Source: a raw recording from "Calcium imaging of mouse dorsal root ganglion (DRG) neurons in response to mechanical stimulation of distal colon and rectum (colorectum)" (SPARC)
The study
Colorectum, spinal nerves and attached T12 to S1 ganglia are kept alive ex vivo in Krebs solution at 32-34°C. The authors stimulate the colorectum mechanically (distension, mucosal shear), then chemically, to characterise its sensory neurons and locate them among the ganglia.

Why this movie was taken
It is one of many recordings surveying ganglia for neurons responding to gut stimuli. This is an L6 DRG of a 25.9-week female, saline group. VGLUT2 sensory neurons express GCaMP6f (brighter when calcium rises). The stimulus, inferred from the file name, is probably graded distension, 15 to 60 mmHg; onset times are not recorded. Only a small share of a ganglion's neurons serve the colon. Top: widefield fluorescence, reduced in size. Bottom: the same field, aligned, showing each spot's rise over baseline relative to its surroundings (black none, white 7%), lightly smoothed; it hides field-wide changes, and movement, focus shifts or debris can light it up. 175 frames, about 35 s (timed from this mouse's other recordings); one frame in 12 kept, so brief events can be missed. Scale not recorded.

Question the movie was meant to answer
Do any neurons in this ganglion change their calcium signal during the recording, and if so which, when and for how long?

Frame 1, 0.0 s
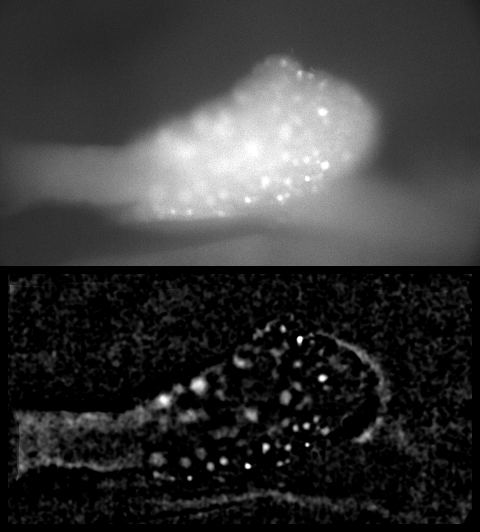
This L6 ganglion houses the cell bodies of sensory neurons, each with a single axon that splits, one branch running to peripheral tissue and the other to the spinal cord. When a colorectal ending is stretched, mechanically gated channels depolarise it and spikes travel toward the cord. Spikes that also invade the cell body open voltage-gated calcium channels there, and GCaMP6f brightens. DRG cell bodies normally receive no synapses, so a response reports a neuron's own axon firing. If distension is the stimulus, the test is which few of these neurons serve the colon and whether they fire briefly or throughout the stretch.

At this moment the ganglion is probably near rest. Compact bright cell bodies along one margin and near the rounded end stand out from a diffuse glow of deeper, out-of-focus neurons, while the tapering end continues into a nerve or root packed with axons. Steady brightness may reflect high GCaMP6f expression, high resting calcium or poor health, not firing. Many cell bodies already sit above baseline, but so do the axon trunk and the ganglion's rim. So widespread a signal fits early bleaching or slight movement better than colon-evoked firing, although ongoing activity in individual cells remains possible. Later frames must show which cells rise and fall independently.

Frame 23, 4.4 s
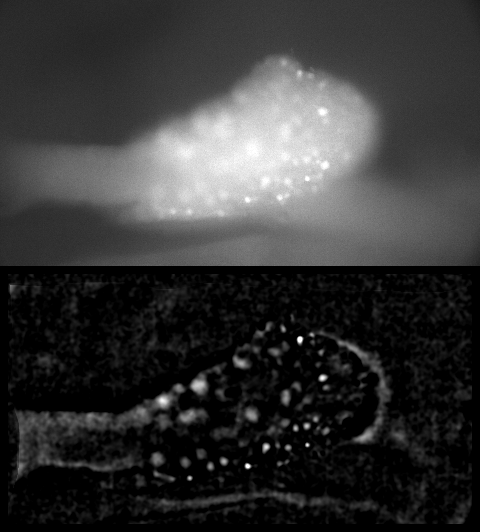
No neuron in this ganglion clearly starts firing over these 4.4 s. The same cell bodies stay above baseline throughout in almost the same pattern, and none brightens convincingly from rest. GCaMP6f usually follows a short burst with a quick rise and a decay over about a second or a few, so independently firing neurons should drift apart. Here dozens hold steady together, along with the axon trunk and rim. The tissue does not move measurably, and the ganglion and the empty bath dim by only about 1 to 2%, so bleaching is too slight to account for the raised pattern. A position or focus that differs from the baseline is likelier.

The two neurons on the margin where the ganglion narrows into the trunk keep their contrast. One small neuron near the ganglion's peak, inward of the bright cells there, loses about a quarter of its excess over its surroundings. Calcium clearing after spikes fired before the recording would explain that, but a fade alone is weak evidence. Either the stretch has not yet begun, or it has not recruited a visible neuron here. Tonic firing at a constant rate would also look flat and cannot be excluded.

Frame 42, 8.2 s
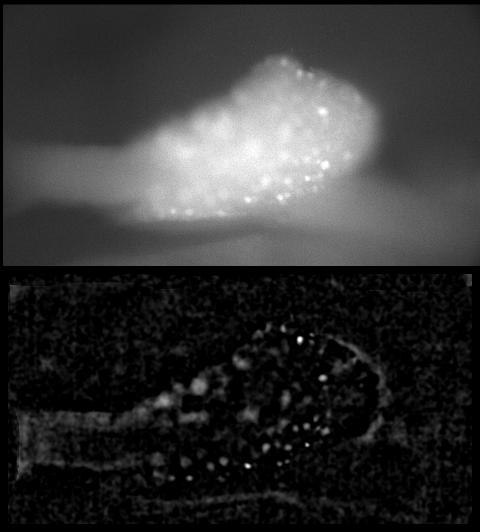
Two small neurons probably fire just before the ganglion starts to move. One near the ganglion's peak brightens between 4.8 and 5.2 s and decays over the next second or so. Another, tucked beside a larger neuron near the lower margin, rises from about 4.8 s and then fluctuates. The tissue stays still until about 5.4 s, so displacement cannot explain either onset. The trigger is unknown: ongoing activity or a stretch that had not yet pulled on the ganglion would both fit.

The ganglion jolts at about 5.6 s and then creeps onward. Three other recordings of this ganglion at other depths start moving the same way at about 4.5 s, and a published version of this preparation stretches the colorectum in 5 s steps from 15 to 60 mmHg (PMC6513768). The jolt is therefore probably the first distension step, although bath flow cannot be excluded.

A small neuron on the rim of the rounded end roughly doubles its excess over its surroundings, from about 6 to 12%, between 6.5 and 7.0 s. Nearby rim spots stay level, so calcium entry is plausible, with some refocusing. The larger blurred neurons, the axon trunk and the rim fade together instead, which fits a shared change of focus rather than many neurons falling silent.

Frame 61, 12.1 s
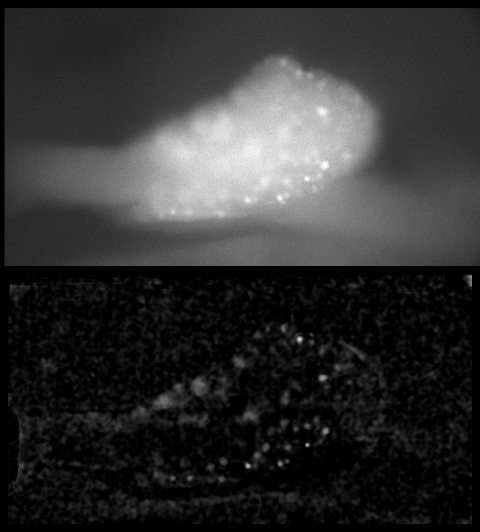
One small neuron inward of the rim in the rounded end probably fires a brief burst. It brightens within about 0.4 s by 9.7 s and decays over roughly the next second, while the ganglion barely moves. The small neuron beside the larger cell near the lower margin also rises and falls, peaking near 8.4 s and again between 10 and 11.5 s, as an irregularly firing afferent would, though drift may contribute to this one.

From about 10.3 s the whole field dims by 4 to 6%, empty bath included, so this is lost light and not a fall in calcium. The rim and the axon trunk lose most of their raised signal, while the two neurons on the narrowing margin and many small, sharp cell bodies fade less. Bleaching alone should not strip the edges so selectively, so slight movement or refocusing deserves more weight there.

The ganglion slips back a little near 10.6 s, about 5 s after its first jolt, as expected if a first weak distension step ended then. By 12.1 s it is moving again.

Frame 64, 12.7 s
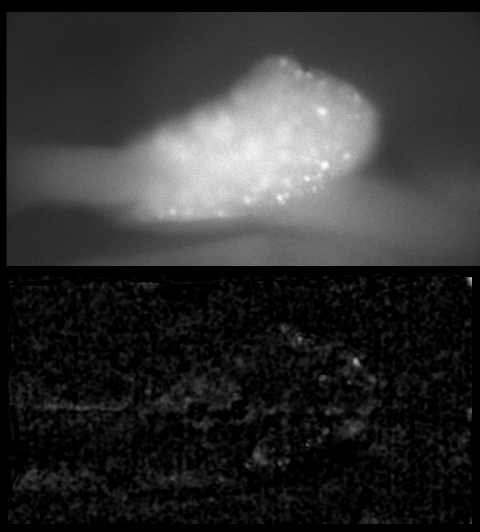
The ganglion moves or tilts abruptly through the focal plane, and no neuron shows convincing firing. Within about 0.6 s, the neurons on the narrowing margin and the small cells along both borders lose most of their raised signal together. GCaMP6f could fall nearly this fast in one cell after a burst, but dozens of unconnected neurons would not stop firing in step. Several small cell bodies blur and leave rings with dim centres, while the trunk's edge brightens as a thin line, as expected if tissue shifts or defocuses. The signal raised since the start therefore depended largely on position and focus.

One small neuron on the rim of the rounded end rises against the trend by 12.7 s. It also looks sharper, so it has probably come partly into focus; a calcium rise remains possible and would have to outlast the movement. This jolt begins about 6.5 s after the first, and the other recordings of this ganglion show the same second shove, so it is probably the next distension step, though no pressure was logged to confirm it.

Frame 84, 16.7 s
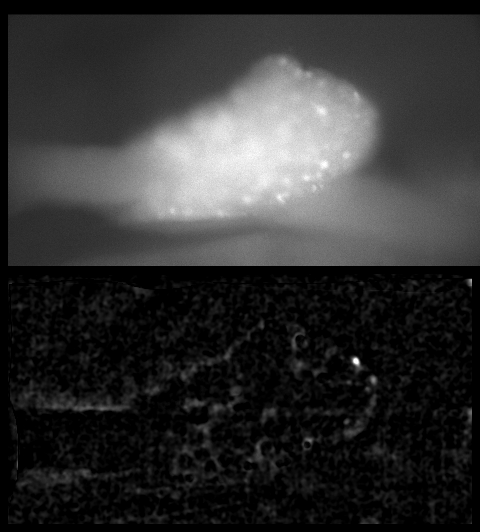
Several neurons in the ganglion now behave independently of the tissue, which is good evidence of firing. The small rim neuron climbs to about 23% above its surroundings by 13.5 s and holds that level through 16.7 s, while most neighbours stay low. A single short burst should have largely decayed by now, so it is probably firing throughout, as a slowly adapting stretch afferent would. Refocusing may still supply part of the signal.

A smaller neuron just inward of it rises from about 13 s, peaks near 14.9 s and is mostly gone by 16.7 s. So slow a climb suggests a run of spikes that then stops, followed by calcium clearance. A third small neuron, farther from the rim neuron and toward the lower side of the rounded end, flickers at 13.1 s and decays over about a second. The cell near the ganglion's peak that brightened around 5 s rises again near 14.5 s.

The rim neuron and its two inner neighbours all rise within about a second of the jolt, so a distension step could have driven them, though nothing here shows the stimulus directly. Rings around other cells and the lit trunk edge still look like displacement.

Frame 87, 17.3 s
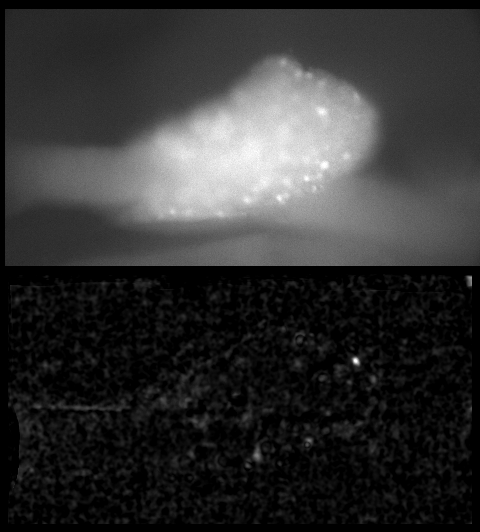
The small rim neuron in the rounded end begins to lose its raised calcium signal as the ganglion settles. Its excess over its surroundings falls from about 23% at 16.9 s to 18% at 17.3 s, although it still stands out strongly. The trunk's edges, the ganglion's rim and the rings around deeper cell bodies fade over the same 0.4 s, as the tissue moves back more than a third of the way. Some of the rim neuron's loss is therefore probably refocusing, but slower spiking would look the same.

This settling starts about 5 s after the jolt, the length of a distension step in published work (PMC6513768), so the pull has probably eased. If firing stopped with it, 0.4 s is too short for the calcium to clear fully.

A faint wedge beside one cell body near the lower margin strengthens. It lies on the small neuron that began fluctuating around 5 s, so a brief calcium rise is possible, but it coincides with the movement and adjoins a ring, which leaves it ambiguous.

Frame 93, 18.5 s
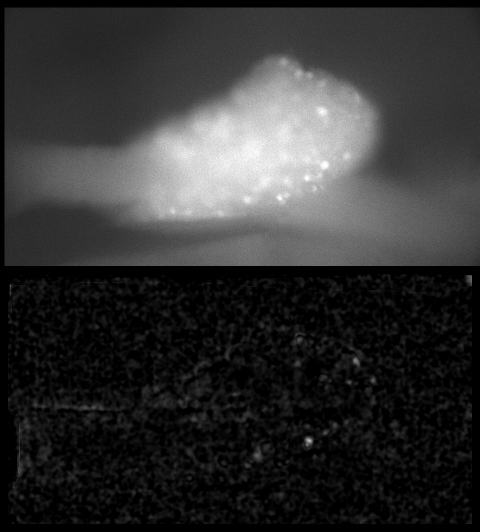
The small rim neuron in the rounded end is probably ending or sharply slowing its firing, about 5 s after its calcium rose. Its excess over its surroundings keeps falling, from about 18% at 17.3 s to 13% at 18.5 s, even though the ganglion is nearly still after 17.9 s. That gradual fall fits GCaMP6f decaying as calcium is cleared, and it follows the release of the ganglion, as expected of a stretch afferent when the pull eases. It has not yet returned to its level before the second jolt.

A small, bright neuron on the lower margin strengthens while the rim neuron fades. Other sharp cells across the ganglion regain contrast in the same second, so this one has most likely come back into focus. The small neuron just inward of the rim brightens slightly near 18 s and fades again, which could be a few spikes, but the rise is near the limit of detection.

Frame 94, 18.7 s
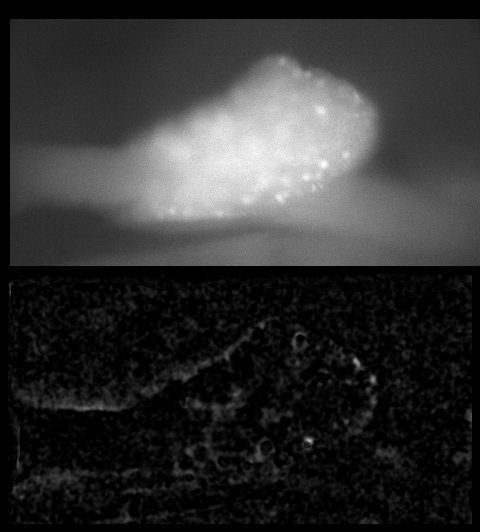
The ganglion jolts again, and no neuron shows convincing new firing. Within 0.2 s, one edge of the axon trunk and the adjoining sloping margin light up as a continuous border, with a darkened strip just inside. Deeper cell bodies gain dim-centred rings, and several small, sharp neurons blur. Axons and unconnected neurons changing together in this pattern points to displacement and defocus, not calcium entry. A distension step pulling on the nerves could cause it, as could bath flow.

The candidate on the lower margin now looks weaker: its compact signal has become a ring with a bright cap on one side, as expected if the cell body shifted. Its rise from 18.1 s was therefore probably mostly movement, though some calcium signal could be hidden beneath. Small spots on the rounded rim strengthen slightly, but the rim brightens with them, so this is no evidence that the earlier rim responder has resumed firing. Only a rise outlasting this movement would suggest recruitment.

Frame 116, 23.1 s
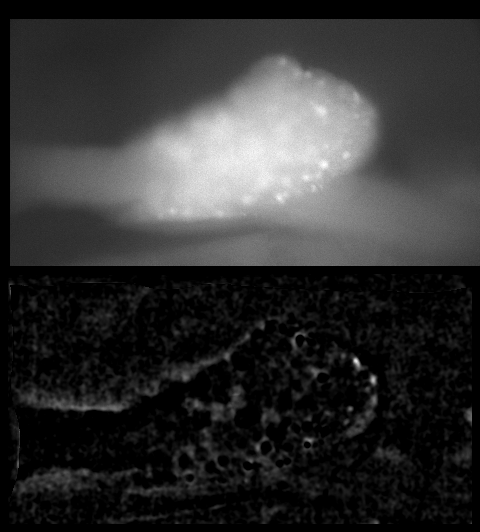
One small neuron toward the lower side of the rounded end, inward of the rim, probably fires repeatedly. It climbs from about 19 s, peaks near 20 s as a compact spot without a ring, then dips and recovers several times, with troughs near 22.1 and 23 s. The trunk border and the rings around other cell bodies stay almost unchanged meanwhile, so the ganglion is held displaced and movement alone explains this course poorly. Irregular runs of spikes with partial calcium clearance between them fit better.

The rim neuron rises from about 13% above its surroundings to 22% by 19.9 s, then eases to 18 to 19% at 23.1 s. A slow decline while the ganglion is held displaced suggests an afferent that adapts, although the lit rim beside it means that focus adds to its signal. This is the same rim cell that rose after the previous jolt. The active inner cell is not the one that peaked near 15 s, which lies closer to the rim neuron; it sits where a brief flicker appeared at 13.1 s.

If the displacement is a distension step, both would be stretch afferents. The lower-margin candidate fades to a dark-centred ring, so movement explains it.

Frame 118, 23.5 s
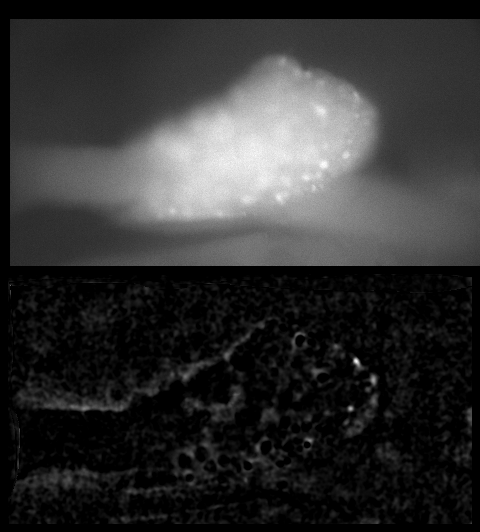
The rim neuron in the rounded end probably stays active. It remains a compact, strong spot through 23.5 s, at about 20% above its surroundings, while the ganglion is still held displaced. Continued spiking would explain calcium kept up for more than 4 s after its rise; slow clearance could contribute, and 0.4 s is too short to tell them apart.

The small inner neuron brightens again between 23.1 and 23.5 s, with no ring around it. It is the same cell that rose near 20 s, so a few more spikes have probably reached its cell body, as happens in an irregularly firing afferent.

Near the lower margin, additional dark centres appear among the deeper neurons by 23.5 s. Several neighbours changing together there suggests a small shift or refocus, not neurons falling silent.

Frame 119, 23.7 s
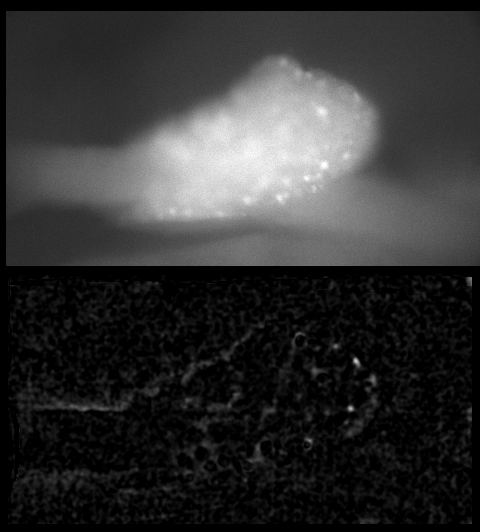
The ganglion settles back toward its baseline position and focus, and the rim neuron in the rounded end starts to dim with it. Within 0.2 s the sloping margin and trunk borders fade, the darkened strip inside them fills in, and the dim centres of the deeper neurons near the lower margin become shallower. Axons and cell bodies recovering together point to tissue moving back, about 5 s after the jolt, as the end of a distension step would produce.

The rim neuron stays compact, but its excess over its surroundings drops from about 20 to 17%. Part of that is probably refocusing, and slower firing may already contribute. The small inner neuron holds its brightness without a ring through the same movement, which makes continued spiking there more credible.

A third spot, farther along the rim, becomes slightly more distinct. It appears as the tissue refocuses, so I would not call it firing yet.

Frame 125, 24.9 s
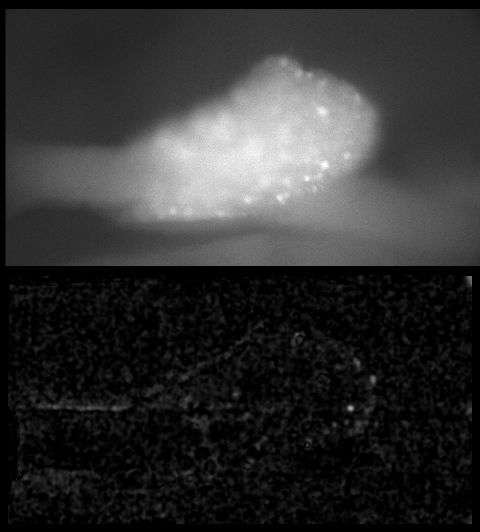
The rim neuron in the rounded end loses most of its raised calcium signal, while the small inner neuron stays active. The rim cell declines steadily, from about 17% above its surroundings at 23.7 s to 12% by 24.5 s. Most of the tissue's movement is over by about 24.1 s, so the later part of this fall fits calcium clearance after firing slows. It has now risen with two successive jolts and faded over about a second after each release, which suits a stretch afferent, although focus changes on the same schedule.

The inner neuron dips near 24.3 s and recovers by 24.7 s, while the rings around deeper cells fade. A dip and recovery in nearly still tissue fit repeated spikes better than one slowly cleared burst.

A third spot farther along the rim persists and is only a candidate. From about 24.6 s the whole field, empty bath included, dims briefly by a few percent, which is lost light and not a change in calcium.

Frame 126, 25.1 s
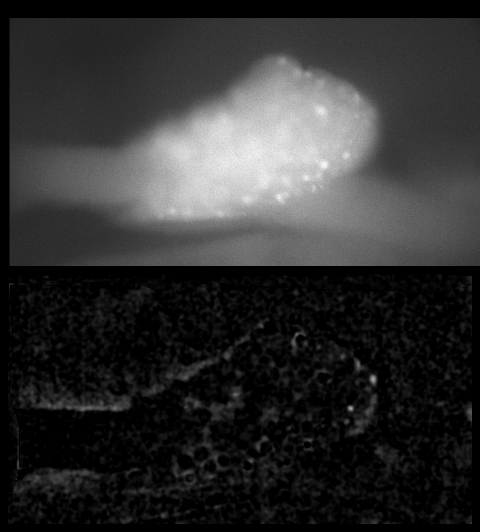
The ganglion jolts again, and no neuron shows convincing new firing. Within 0.2 s the trunk borders and sloping margin light up, the trunk between them darkens, and many deeper neurons become dim-centred rings. Axons and unconnected cells changing together again indicates displacement and defocus.

Counting the small first jolt, movements now begin at about 5.6, 12.1, 18.7 and 25.1 s, roughly 6.5 s apart, and each of the earlier ones was followed by at least a partial return after about 5 s. Three other recordings of this ganglion move on nearly the same schedule. That matches four 5 s distension steps with a short rest between them, and published work on this preparation used 15, 30, 45 and 60 mmHg for 5 s each (PMC6513768). Spontaneous colon contractions would hardly repeat so exactly. Which pressure belongs to which jolt remains a guess.

The ringless inner neuron keeps its signal through the jolt. The rim neuron that rose with the two previous jolts does not brighten at once this time. Another rim spot strengthens as the rim beside it brightens, so displacement is sufficient to explain it.

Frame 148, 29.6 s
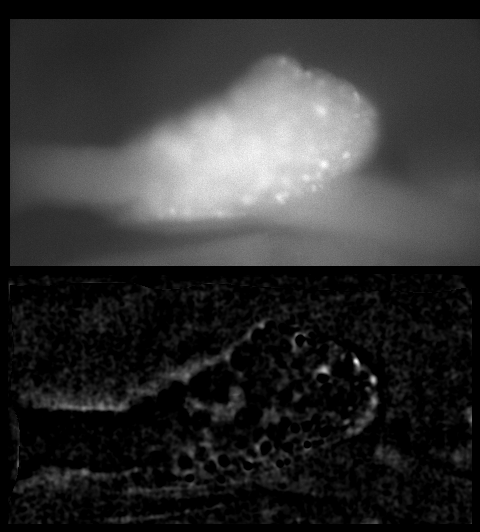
The rim neuron in the rounded end probably starts firing again, about 2 s after the jolt. Its excess over its surroundings stays near 12% until 27.2 s, jumps to 19% by 27.6 s and remains raised through 29.6 s. The ganglion is held still, and the neighbouring rim spots do not change, so movement explains this rise poorly. It is the clearest sign so far of calcium entry in this cell, although the late start shows that its firing is not locked simply to the jolt.

The small ringless inner neuron does the opposite. It weakens from 26.6 s and is nearly gone by 27.4 s, ending about 8 s of fluctuating activity, with only faint rebounds near 27.8 and 29 s.

A cap beside the brightest neuron strengthens from about 27 to 28.2 s. In another recording of this ganglion at a different depth, a small neuron at that spot brightens only during the corresponding last displacement, so the cap is probably that neighbour, slightly out of focus, and not a shifted bright cell. A threshold reached only by the strongest stretch would explain it. Other rim spots stay raised among lit tissue and remain uncertain.

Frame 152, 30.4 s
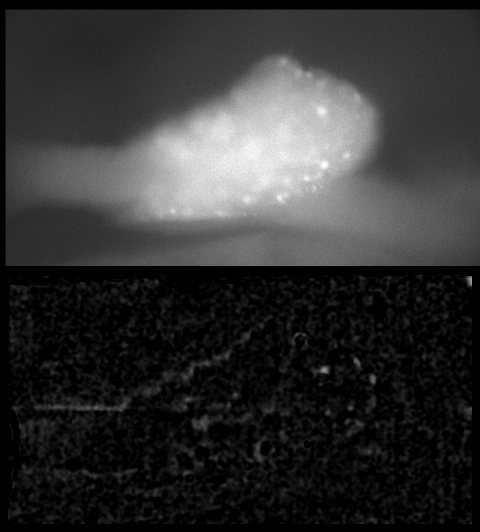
The ganglion settles back toward its baseline position, and the neurons raised during the displacement begin to fade. From 29.8 to 30.4 s, the trunk borders thin, the darkened axon trunk fills in, and most dim-centred rings around the deeper neurons shrink away, so axons and cell bodies recover together. The release comes about 5 s after the jolt, like the earlier ones, and the other recordings of this ganglion release at nearly the same point. That fits the end of a distension step better than bath flow or spontaneous contractions.

The rim neuron falls from about 19 to 14% above its surroundings. Refocusing accounts for part of this, since neighbouring rim spots drop too, but reduced firing as the pull eases probably contributes.

The cap beside the brightest neuron survives, weaker, after the dark patch next to it disappears. A calcium signal that is still clearing in the small neighbouring neuron would explain why it outlasts the displacement pattern.

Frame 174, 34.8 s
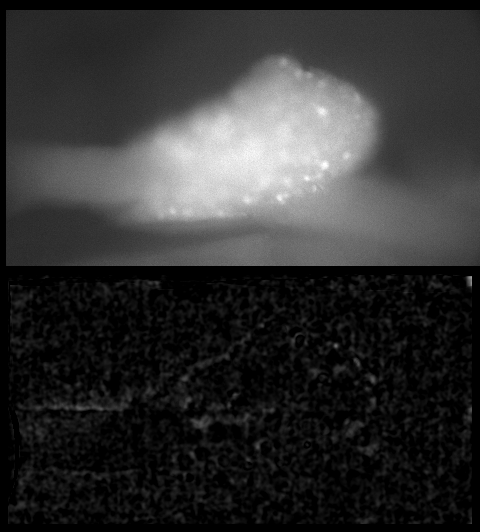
The ganglion stays near its settled position to the end, and the neurons that were raised complete their decline. The cap beside the brightest neuron is gone by 31.2 s and does not return. The rim neuron sinks to about 10% above its surroundings by 31.6 s and stays there, so its calcium takes 1 to 2 s to clear after the release. The small inner neuron flickers weakly near 30.6 s and then goes quiet.

No further jolt comes near 31.5 s, when another would have been due. Four displacements of about 5 s and then quiet match a completed set of four distension steps, although the pressures themselves are not recorded.

At about 34.6 s the rim neuron brightens abruptly, from 9 to 13%, while the tissue is still. A few spikes without an obvious pull would explain it, which suggests some ongoing or delayed activity in this cell. Another tiny rim spot strengthens around 34 s, but it borders a dark centre, so displacement could explain it.

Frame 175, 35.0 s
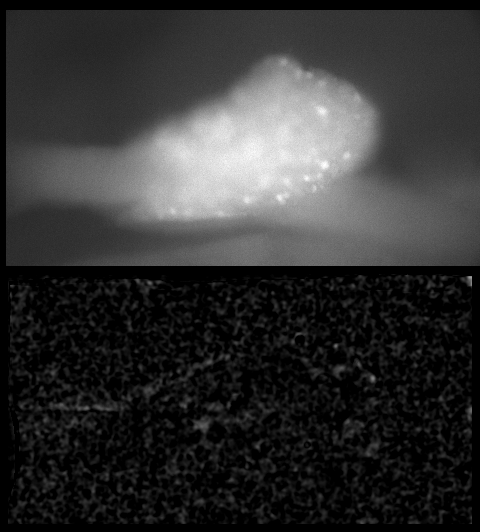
No neuron starts firing in the last 0.2 s, so the recording ends with the ganglion nearly settled and almost quiet. The rim neuron that brightened just before 34.8 s is easing slightly, as calcium clearance would produce, though the change is close to the noise. The trunk border and the rings around deeper cell bodies stay faint. The finer grain covers empty bath as well as tissue, so it is imaging noise, not scattered activity.

Steady firing that began before the recording would look flat and cannot be excluded. A handful of small neurons probably fired. The rim neuron is the best candidate for a stretch afferent, since it was raised in each of the last three displacements and faded after each; the inner neurons fired less regularly. Whether any of them serves the colon is likely but unproven, because the pressure trace is missing and tissue focus changed on the same schedule.

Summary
Sensory neurons in this L6 ganglion carry spikes from peripheral endings toward the cord, and calcium entering an invaded cell body brightens GCaMP6f. From 0 to about 12 s many neurons sat above baseline, but axon trunk and rim did too, and all faded together, so this pattern reflects position and focus. The ganglion was displaced four times, slightly from about 5.6 s and then strongly from 12.1, 18.7 and 25.1 s. The three strong displacements lasted about 5 s each, and a slight slip near 10.6 s marks the likely end of the first. Three other recordings of this ganglion move on almost the same schedule, and published work with this preparation used 5 s steps of 15, 30, 45 and 60 mmHg (PMC6513768), so these are probably the distension steps. Against this movement, a few small neurons changed on their own. A rim neuron was raised in each strong displacement, two neurons inward of it fired in different bouts, and two others brightened just before the first jolt.

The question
Yes, a few neurons probably changed their calcium, while most show no change separable from movement. The rim neuron was strongly raised from about 12.7 to 17 s and 19 to 23.7 s, fading over about a second after each release, and again from 27.4 to 30 s, when it jumped in still tissue; focus adds to its signal. One inner neuron rose briefly at 9.7 s and from 13 to 16.5 s. A different inner neuron flickered at 13.1 s and fluctuated from 19 to 27 s. A neuron near the ganglion's peak brightened at 5 s and perhaps from 14.5 to 18.5 s, and one near the lower margin fluctuated from 4.8 s. A neuron beside the brightest cell probably rose only in the last displacement. Constant firing and brief events between kept frames could be missed. Without a pressure trace, colonic identity is likely for the rim neuron but unproven.

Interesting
1. The rim neuron rose at once with the second and third displacements but about 2 s late in the last. It could be adapted by earlier stretch, driven by colon contractions during the step, or partly a focus artefact. Confidence that calcium contributes is moderate to high; the cause of the delay is open. A pressure log, a colon video and a calcium-insensitive reference would separate these.

2. Two neurons brightened 0.4 to 0.8 s before the ganglion first moved. They may be ongoing activity, or afferents sensing stretch before it tugs on the nerves. Confidence that they are real is moderate, and confidence in either cause is low. Repeats with logged valve times, and blocking conduction in the peripheral nerve, would test this.

3. At another depth, a neuron at the place of the cap beside the brightest cell brightens only in the last displacement, which suggests a high threshold. If the steps ascend, it would be a candidate nociceptor. Confidence is moderate for the response and low for the class. Randomised pressures, colon retrograde tracing and staining for CGRP would distinguish it from a cell that responds late for other reasons.

